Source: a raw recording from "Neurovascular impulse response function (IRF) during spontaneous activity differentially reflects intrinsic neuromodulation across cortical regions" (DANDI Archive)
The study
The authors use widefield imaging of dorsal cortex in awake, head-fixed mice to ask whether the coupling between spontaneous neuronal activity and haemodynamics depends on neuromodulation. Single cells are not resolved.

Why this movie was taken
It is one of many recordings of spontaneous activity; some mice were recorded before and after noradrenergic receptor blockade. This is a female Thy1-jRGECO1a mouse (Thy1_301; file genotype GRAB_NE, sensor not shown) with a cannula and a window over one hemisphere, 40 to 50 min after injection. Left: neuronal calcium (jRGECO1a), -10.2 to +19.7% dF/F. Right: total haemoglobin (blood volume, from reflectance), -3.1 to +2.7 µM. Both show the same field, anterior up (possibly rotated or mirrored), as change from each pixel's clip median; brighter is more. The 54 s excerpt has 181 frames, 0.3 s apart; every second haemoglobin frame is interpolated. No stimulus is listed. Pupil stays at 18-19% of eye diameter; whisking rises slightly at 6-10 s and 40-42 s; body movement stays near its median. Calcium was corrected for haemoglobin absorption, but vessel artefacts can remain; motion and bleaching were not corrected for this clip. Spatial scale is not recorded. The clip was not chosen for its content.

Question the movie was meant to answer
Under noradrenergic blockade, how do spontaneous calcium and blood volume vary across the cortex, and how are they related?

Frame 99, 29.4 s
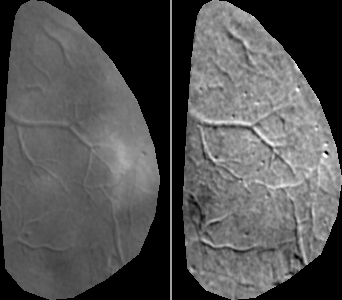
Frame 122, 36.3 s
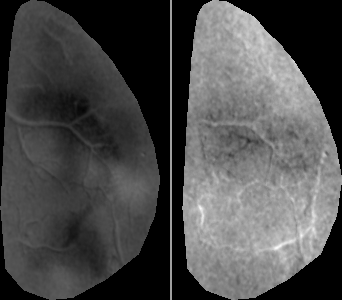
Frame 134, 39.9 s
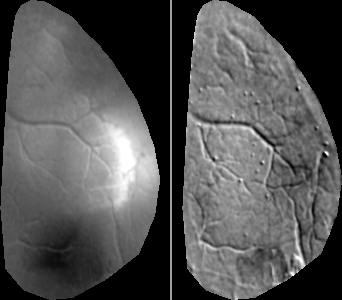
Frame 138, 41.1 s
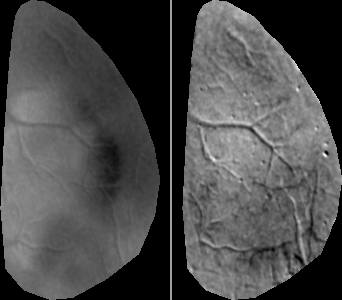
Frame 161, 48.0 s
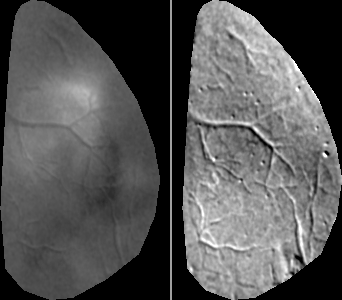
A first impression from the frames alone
A blood-volume deficit appears to migrate from posteromedial to central and lateral cortex, and may recur about every 10-12 s. The notes treat the posteromedial, central and lateral deficits mostly as separate events with poor calcium matches. In the sheets they can be read as one moving deficit. Haemoglobin is low posteromedially at 29.4 s, across posterior-central tissue at 30.6-32.4 s, centrally at 33.9-36.3 s and laterally at 36.9-38.4 s, while posterior arterioles refill behind it at 35.4-36.3 s. A similar order begins posteriorly at 41.1-41.4 s, lies posterior-centrally at 43.2-44.7 s and is central to lateral by 46.2-48.0 s. A new posteromedial deficit is present at 50.7-52.8 s. That is a travelling phase near 0.1 Hz, the band where arteriolar vasomotion is established. I infer that a vasomotor wave, less closely tied to local firing, rides on the neurovascular response. This would explain both the posteromedial mismatch and the rises that start before their bursts. Two passages are few, and calcium troughs also move between these territories, so a lagged neuronal cause is not excluded.

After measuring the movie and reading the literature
Posterior blood-volume swings only look like waves
In one 54-second recording from a quiet mouse, a patch of low blood volume twice seemed to travel forward across the cortex, but such sequences arise as often by chance; what stands out is a roughly ten-second blood-volume swing at the back of the cortex that the recorded nerve-cell calcium does not predict, in this one mouse.

The proposed travelling vasomotor wave fails its main tests. Two passages are visible, but ordered posterior-to-lateral chains follow only 2 of 7 posteromedial troughs, whereas surrogates with the same spectra and spatial covariance yield 3.3 per clip (P=0.87). Direction is no steadier than chance (P=0.28), and the order repeats in 0 of 5 other movies, running nearly opposite in the same mouse 20 min later. The test needed to settle it, phase maps over full 10-minute recordings, cannot be run on these excerpts.

What is seen is real change in blood volume. Lows fall posteromedially at 30.0 and 41.4 s, posterior-centrally at 31.8 and 42.6 s, centrally at 36.6 and 46.2 s and laterally at 37.8 and 46.2 s. Motion-like vessel-edge signal lies at 0.3-0.4 Hz; removing it keeps all but the second lateral trough.

The sturdier feature is posterior. Posteromedial blood volume swings near 0.092 Hz, in six cycles, across 84% of posterior-medial pixels and no lateral ones. That confinement argues against a systemic rhythm. Recorded calcium predicts it poorly: functions learned from other blockade clips reach r=0.32 and 0.11 in posterior cortex but 0.68 laterally, and neither local nor distant calcium beats time-shifted calcium. Two measurements temper this. A haemodynamic response function itself favours this band, so random drive shows a similar peak in 77-87% of runs and equal regularity in 1.3-3.4%. And posterior prediction is weak in 2 of 4 blockade clips, both from mouse 301; in mouse 307 it is good (0.47-0.80). The rhythm recurs in 1 of 5 other movies, again mouse 301 under blockade.

I conclude that a poorly predicted posterior swing and separate, mostly calcium-coupled central and lateral changes lined up by chance (about 70%). Against this, lows left after removing calcium still move forward, and the 45-46 s low is only partly explained; a wave below 0.6 uM could be missed. The cause of the posterior swing is untested: vessel tone, pressure, interneurons and sleep were not measured. Clip-median subtraction and a 54 s excerpt may exaggerate both 'deficits' and recurrence.

Vasomotion largely independent of neural activity, sometimes travelling, is published in anaesthetised rat (PMC12715225), and 0.1 Hz blood-volume power rises in mouse NREM sleep (PMC7758068). Only posterior confinement in two clips of one mouse is left as new, with drowsiness and blockade confounded. The record does not mention it; the paper could not be read.

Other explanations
1) One true vasomotor wave (first reader): 13%. For: residual movement, published waves. Against: chains P=0.87, direction P=0.28, no repeat in 5 movies, opposite direction in the same mouse. The direction test recovers an injected wave of 0.6 uM but not 0.3 uM, so a weak or brief wave is not excluded.
2) Lagged recorded calcium produces the whole path: 10%. For: part of the first lateral low is predicted (36.6-37.5 s). Against: external models explain only 26-28% of variance at 29-50 s, the in-sample upper bound 33%.
3) Systemic pressure or respiration: 4%. Against: 0% of lateral pixels carry the rhythm. Not measured.
4) Projection, processing or excerpting: 3% for the swings. Widefield summing over depth and vessels cannot separate arterioles from tissue; frame interpolation acts at 0.6 s, too fast to create 10 s swings. Clip-median subtraction makes each 'deficit' relative, and a 54 s excerpt could make a few cycles look regular and two sequences look recurrent: that is a main weakness and part of the chance reading.
Context: drowsiness. The pupil is small and steady; 0.1 Hz HbT power rises in NREM (PMC7758068). Sleep was not scored, so it is confounded with blockade.

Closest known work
Nearest opened: PMC12715225 (passages), anaesthetised rats: vasomotion near 0.1 Hz largely independent of neural activity, sometimes a travelling wave along MCA branches (4.1 mm/s in one animal, 11.2 mm/s from the group average). Same: band, weak neural prediction. Differs: awake mouse, noradrenergic blockade, posterior confinement, no supported travel. Left as new: only the posterior confinement in 2 clips of one mouse.
PMC7758068 (opened, passages): head-fixed mice, 0.1 Hz HbT power 6.7 in NREM against 0.9 in awake rest; coherence with neural activity is higher in NREM, unlike the posterior mismatch here.
PMC12159494 (opened, passages): travelling haemodynamic waves near 0.1 Hz in LPS-inflamed rat cortex, awake too; inflammation, ultrasound.
PMC12361817 (opened, passages): transient vasomotion in awake mice by laser speckle; its introduction calls it patchy, neighbouring arterioles even propagating oppositely; no calcium.
PMC11257831 (Broggini 2024) and PMC10581232 (Munting 2023): could not be opened; known only through citations as long-wavelength vasomotor waves and pial propagation.
PMC4922613 (abstract only): local plus global haemodynamic components in awake mouse visual cortex.
PMC12692548 (abstract only): review of noradrenergic slow vasomotion.

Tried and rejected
The AR(1) rhythm null (P<=0.001) was too lenient; response-filtered calcium gives 1.3-3.4% in this clip and, in rec_16137807, 0.9-1.4% posteromedial but 19-23% posterior-central. 'Rhythm exceeds any neurally driven band' is therefore not claimed. A general posterior decoupling under blockade was rejected: mouse 307 is well predicted. Local posteromedial-to-posterior-central spread as a rule was rejected (raw trough orders vary). Blockade-trained response functions do not transfer to baseline (r -0.06 to 0.10, main row). Complex-SVD index (0.50 main, 0.49 rec_16137807) is no evidence of a wave: two modes share the clip. The posteromedial in-sample fit (r=0.59) lies below the shift-null median 0.68. The chain count is uninformative in the noisy baseline (19 forward, 18 reverse). Not possible here: 10-min recordings, blood pressure, sleep scoring, vehicle control, vessel diameter.

